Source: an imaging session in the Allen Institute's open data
# Upper motor cortex follows the trial and the spout, whether or not its cells earn the water

In this session three neurons in a mouse's motor cortex were each given a turn at controlling a water spout. None clearly learned to fire more. The first earned water on every trial, but noise in its signal would have been enough to do that. The third looked like a steady failure, mainly because the image was fading.

The more interesting activity was in cells that controlled nothing. Beside the first neuron, five cells divided each trial among them. Four switched on together as it began, one of those fired again early in a run of licks, and a fifth stayed quiet until the drink was ending. Later, when the spout was creeping forward in rare, irregular steps, the cortex brightened faintly after single steps of less than a millimetre. One cell that already responded to the start of a trial was then put in charge of the spout, and its response barely changed.

## The circuit and the task

The cells lay about 125 µm deep in primary motor cortex, near the top of layer 2/3. Other work shows that this layer receives sensory input as well as contributing to movement. In the whisker part of motor cortex, somatosensory cortex and thalamus excite its pyramidal cells, along with the inhibitory cells that restrain them (Goz and Hooks, 2023, PMC10167893).

The mouse, a four-month-old female, was head-fixed under a two-photon microscope. She made the red calcium indicator jRGECO1a from a transgene that labels mainly pyramidal neurons (PLoS One, 2018, PMC6181368). Activity is given here as the percentage rise in fluorescence above a cell's resting level, an indirect measure of firing. The mouse had also had a virus injected near the locus coeruleus, the source of cortical noradrenaline, but nothing here measures that system.

Each trial began with the spout pulling away, followed 0.2 s later by a tone. Whenever one chosen neuron, the target, was brighter than a threshold, the spout stepped back toward the mouth, faster the brighter the cell. Eleven steps of 0.68 mm within 10 s, followed by a lick, released water and counted as a hit. After a hit, the next trial waited until the target was quiet. In a published study of this task, mice raised the target's activity within tens of trials, and more than that of its neighbours (bioRxiv, 2026, PMC12991118).

Here there were three blocks, of 14, 18 and 27 minutes, each with its own target. The experimenter picked 13 cells for the first block and a fresh set of 19, which may include some of the same cells, for the other two. The mouse's training history is unknown, but she already anticipated the water, licking before the spout had fully arrived on 48 of the first 53 trials.

## Four cells switch on together when a trial begins

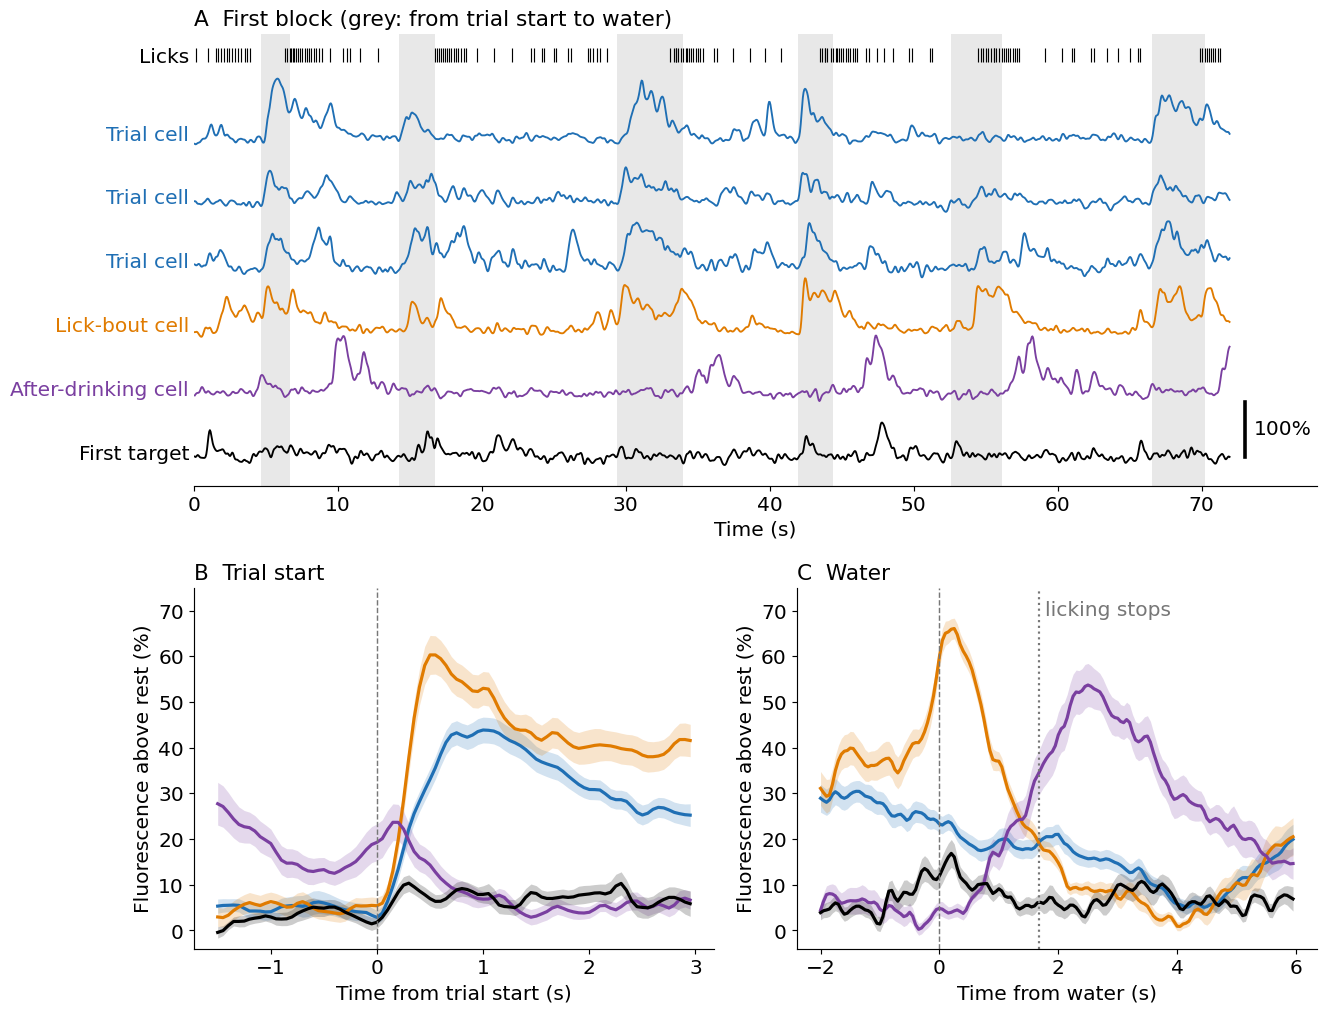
Activity in the first block was very unequal. Six of the 13 cells produced 5 to 10 large calcium transients a minute, and the other seven produced fewer than one every two minutes.

Four of the active cells responded strongly to the start of a trial (blue and orange above; shading around averages is the standard error). They brightened by 23 to 44% over the first second, each responded on 81 to 88% of starts, and they reached half their peak in 0.3 to 0.5 s. The seven quiet cells rose by only 3.6% on average, so a general glow from the surrounding tissue cannot explain the response. The four also stayed on. In slow trials they were still 17 to 31% above rest after two to three seconds. Their response did not depend on how long the mouse had waited, which ranged from 4 to 47 s, and it did not predict how quickly the spout would arrive.

These cells were linked outside trials too. During the waits, their pairwise correlations were 0.42 to 0.56, against 0.12 with the quiet cells. In a short recording made before the block, the same pairs correlated at 0.62 to 0.78. The four were therefore active together before the day's task began. Each member also had transients of its own, which argues against one cell having been counted several times.

The likely mechanism is a shared input, perhaps reinforced by connections among the four. My guess is that it concerns the body. A mouse that has just lost its spout may brace, reach or whisk, and the brain did shift by a fraction of a micrometre in the seconds after each start. So small a shift is unlikely to create signals this large in only some cells, but it suggests that the animal moved. Movement and arousal cannot be told apart here.

## One cell fires early in a licking bout, with or without water

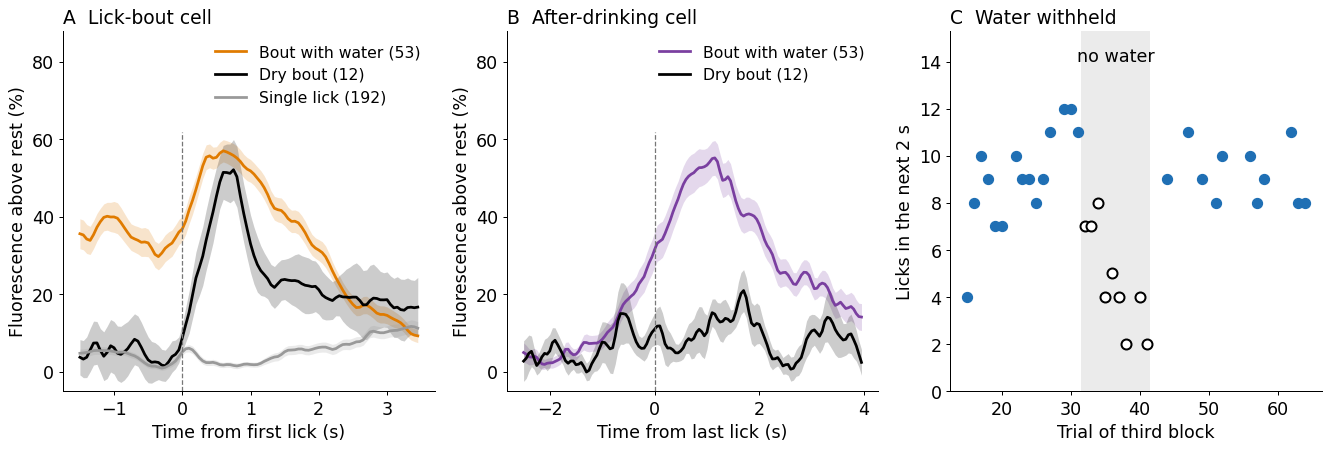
One of the four had a second peak, reaching 66% a quarter of a second after water was released. That looks like a reward response, but the mouse supplied a test by sometimes licking the dry spout between trials. In 12 dry bouts of four or more licks, the cell rose by 38% and peaked nearly as high as it did with water (panel A). The other three rose less, by 9 to 21%. Across 192 single licks the cell did almost nothing, changing by −1%.

The cell did not simply track the tongue, either. By 1.2 s after the water its signal had more than halved, while the mouse was still licking about six times a second. Nor did it lead the bout: in dry bouts it reached half its peak 0.3 s after the first lick. Only 9 of its 30 large transients during waits came with such a bout, and small shifts of the brain, a sign of body movement, accounted for about 40% of its variance.

My guess is that it follows a posture or effort that often goes with vigorous licking. Its response at the start of a trial could have the same origin, because licks at a spout that was out of reach went undetected.

## Another cell fires after drinking and is silenced during trials

A fifth cell took over as the others faded. It peaked at 52% about 2.5 s after the water, whereas licking typically stopped at 1.7 s. It responded after 44 of the 53 rewards. Stopping licking was not enough to drive it: it averaged 47% just after rewarded bouts and 10% just after dry ones (panel B).

This was also the one clearly suppressed cell in the block. From a second into the trial until the spout arrived, it was strongly active for 1.3% of the time, compared with 13% during waits. Both figures cover the same period, 5 to 20 s after the last drink, so the difference is more than the decay of the previous response.

The cell could signal that water has been obtained, since reward responses are known in mouse motor cortex (eLife, 2022, PMC8856656). It could equally follow swallowing, or relaxation after effort. The dry bouts were shorter than the rewarded ones, about 0.9 s against 2.5 s, so water was not the only difference between them. The cell's onset was also no more tightly tied to the water than to the last lick.

Its silence might come from inhibition recruited by the four trial cells. Against that idea, it did not dip when they became active during waits, and its correlation with them then was slightly positive, about 0.1. A change of input with the phase of the task is the simpler explanation.

These roles were stable. Each of the five strong cells kept its preferred phase of the trial in both halves of the block. The pattern of start responses across the 13 cells correlated at 0.98 between halves. It reached about 0.9 within each later block, but only 0.8 and 0.4 without the one strongly responsive cell in that set. The after-drinking response, if anything, grew, from 36% to 52%, although a steady trend across trials was not significant.

## The targets' success depended mostly on their distance from threshold

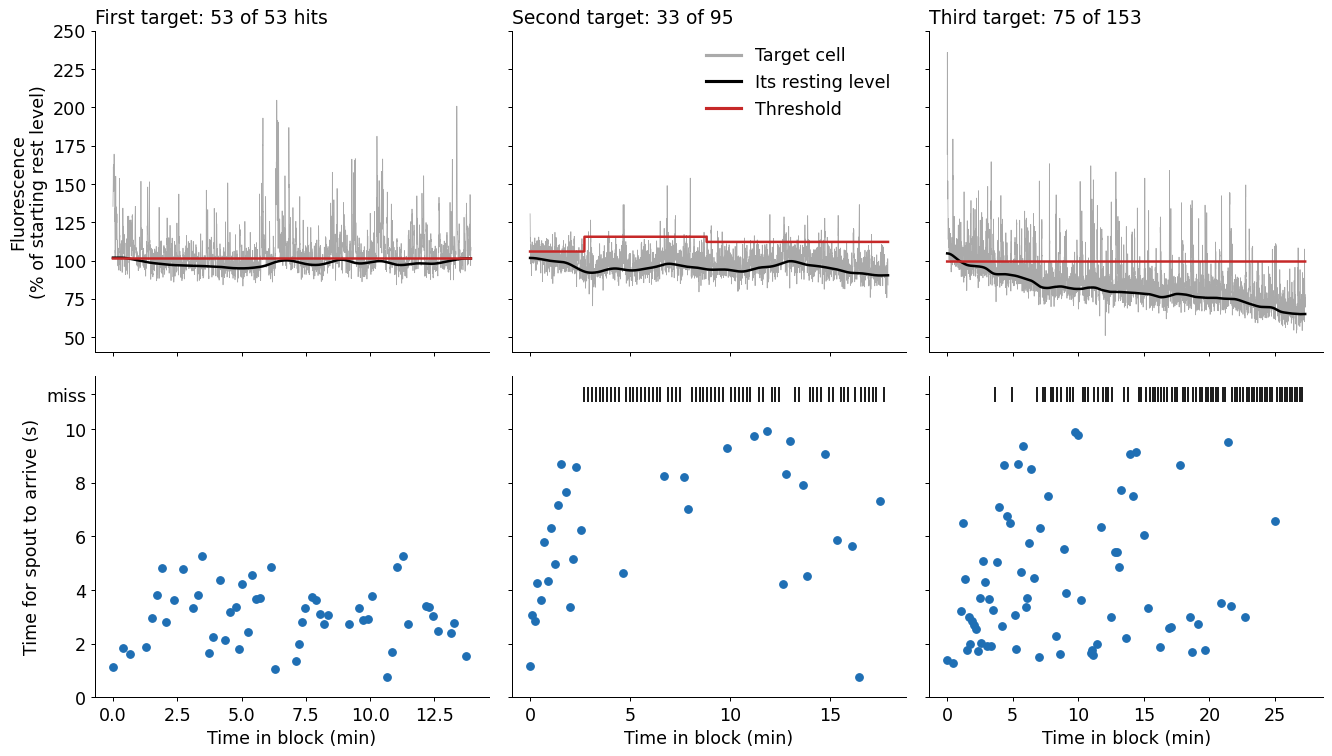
The first target took little part in this sequence. It averaged 5% above rest during trials and 8% during waits, although the rule that it be quiet before a trial exaggerates that contrast. Yet it scored 53 hits in 53 trials, in a median of 3.0 s and with no improvement over the block.

Its threshold lay only 3% above its resting brightness, while the signal flickered by about 13% from one image to the next. Replaying the recorded signals through the spout's control rule reproduced 95 to 100% of outcomes in each block, so it is possible to ask what other signals would have earned. Pure noise, with no firing at all, also scored 53 of 53, in a median of 4.2 s. The cell's real activity saved about a second, and saved just as much when it was shifted in time to have no relation to the trials.

The second target was nearly silent, with 0.9 large transients a minute. It had shown 5.8 a minute in a brief recording before the task, but a cell picked for looking lively will often be quieter afterwards. It scored on all of its first 16 trials. The experimenter then raised the threshold from about 7% to about 20% above rest, and it scored on 17 of the remaining 79.

The third target went from 29 hits in its first 31 trials to 3 in its last 30. During that block every cell's resting fluorescence fell, by a median of 40%, for an unknown and probably optical reason. The target dimmed by 34% while its threshold stayed fixed. With the dimming removed, the same activity would have brought the spout in on all 153 trials. So would noise alone, because the threshold began at the cell's resting level. Its transients kept their rate and were only slightly smaller in the last five minutes, although tiredness or satiety may have contributed at the end.

Neither later target earned many more hits than time-shifted copies of its own activity. In replay they scored 28 against 25, and 77 against 73. Across all three blocks, hit rate said little about control.

## The cortex seems to answer single steps of the spout

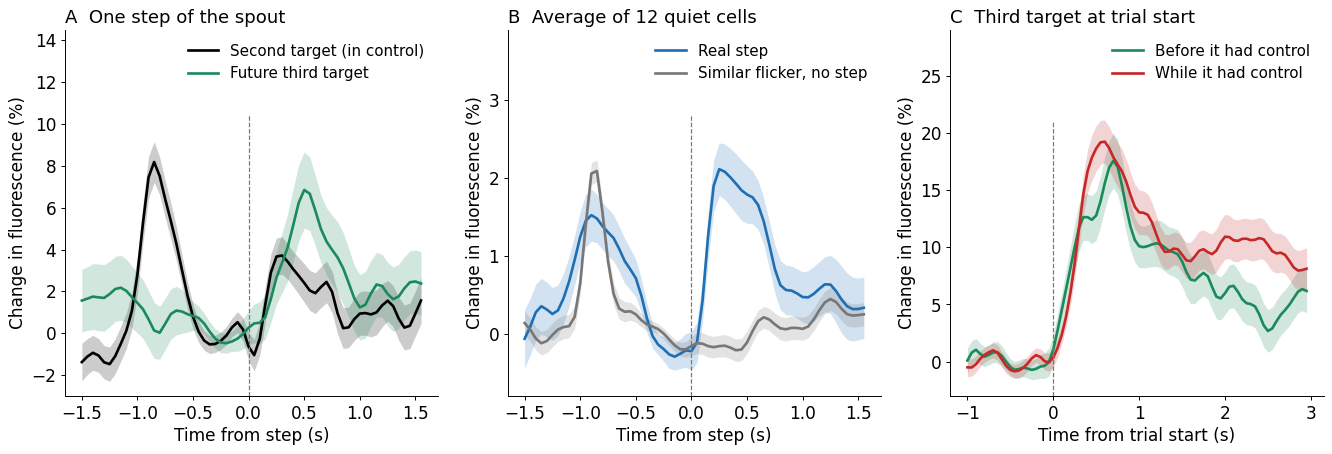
The second target's silence created a useful experiment. The spout advanced in occasional steps, triggered by small flickers in that cell, which its neighbours faintly shared. In this block and the next, the apparatus took about 0.9 s to turn brightness into movement, compared with 0.2 to 0.4 s in the first. The delay separates the signal that caused a step from whatever the step caused.

Both appear in panel A. The controlling cell peaked about 0.9 s before each step. After the step came a second, widespread rise. Across 136 isolated steps with no detected licking nearby, 17 of the 19 cells brightened on average. The 12 quietest cells rose by 1.7% (95% interval 1.2 to 2.3%), beginning about 0.15 s after the step. Similar flickers that produced no step were followed by no rise (panel B). The effect recurred in the third block, at 1.4%.

So small and diffuse a signal may come from the axons and dendrites around the cell bodies, and need not mean that 17 neurons fired. About nine steps in ten also briefly jolted the image, either because the motor shook it or because the mouse flinched. A mechanical artefact is therefore possible. It seems the less likely explanation, because the rise lagged the jolt and outlasted it, and 42 similar jolts away from any step brought no rise on average.

The cell that later became the third target gave a slower answer, averaging 4.7% and peaking at 0.5 s. It responded clearly to 15% of steps, against 5% of control moments. But another cell rose about as much, and its average margin over the diffuse rise was within chance in this block, so a response of its own is only suggestive. More generally, the cells that brightened most after steps also did so at the start of the trial, when the spout withdraws, with rank correlations of 0.68 and 0.83 in the two blocks.

A plausible source is the sound of the motor or touch on the whiskers; in the published version of the task, a pole on the spout lets the whiskers sense its approach. The signal could arrive directly through sensory pathways or by way of a small movement that the step provokes. Either route would tell the local circuit that the spout had moved.

## The third target kept the response it already had

This cell was followed for 95 trials as a bystander and then for 153 as the target. It was already the most active of the 19, and the only one with a large response to the start of a trial. That response averaged 12.5% before it had control and 14.5% afterwards (panel C). The difference of 2 points has a 95% interval of −2.5 to 6.6. Its large transients came at 5.1 and 5.3 a minute, and its start response did not grow significantly as the dimming made the task harder.

The existing response was still useful. It averaged 31% on trials in which the spout arrived within 3.5 s, and 9% on the rest. In replay, the cell's real timing gave 39 such quick arrivals, against about 25 when its activity was shifted in time (p = 0.03). The quick successes therefore drew on a reaction that the cell had shown when it was worth nothing.

One result leans the other way. Between 1.5 and 3 s into the trial, the cell was somewhat more active when it had control, at 9.7% against 5.7% (p = 0.07). That could be the beginning of learning. It could also be feedback, because a cell that moves the spout and responds to the spout can excite itself by way of the apparatus. This remains a guess. Once the cell was in control, any response to a step was entangled with the activity that had caused it.

## Missing water changed licking more than it changed these cells

For ten trials of the third block the water was switched off, and the mouse scored on nine of them. She noticed. Licks in the 2 s after the expected water fell from a median of nine to four, declining from seven or eight on the first dry hits to between two and four on the last (panel C of the second figure). The next real drop restored nine licks at once.

None of the 19 cells reliably distinguished dry hits from rewarded ones. Nine trials make a weak test, and the after-drinking cell, which would have been the best candidate, belonged to the earlier set.

A hint of a signal about failure came from the former second target. In the third block its start response was 9.7% after a miss and 3.4% after a hit. Misses clustered late in the block, and allowing for that left a gap of about 4 points (p = 0.04). But this was one of 19 cells tested, it showed no such difference in the second block, and after a miss the spout withdraws from a different place, so it is only a lead.

## What this suggests about the circuit

This is one session in one mouse, with hand-picked cells, so the fractions are not a census of the layer. The cells lay in a single plane and their positions were not available, which leaves open how similarity depends on distance or depth.

Within those limits, the top of layer 2/3 appears as a quiet population containing a few cells with strong, stable places in the animal's routine: engaging with the trial, licking vigorously and finishing a drink. These may largely reflect the movements made at each stage, and none required control of the spout.

The lack of clear learning differs from the published result, and the conditions offer possible reasons. The first target had no need to change, the second rarely fired, and the third faced a steadily receding threshold. The last two also worked with a delay approaching twice the published average of 0.53 s. My guess is that learning needs a target whose firing reliably and promptly changes what the animal senses. The brightening after single steps suggests that news of the spout did reach this cortex, but it arrived about a second after the activity that had caused the movement.

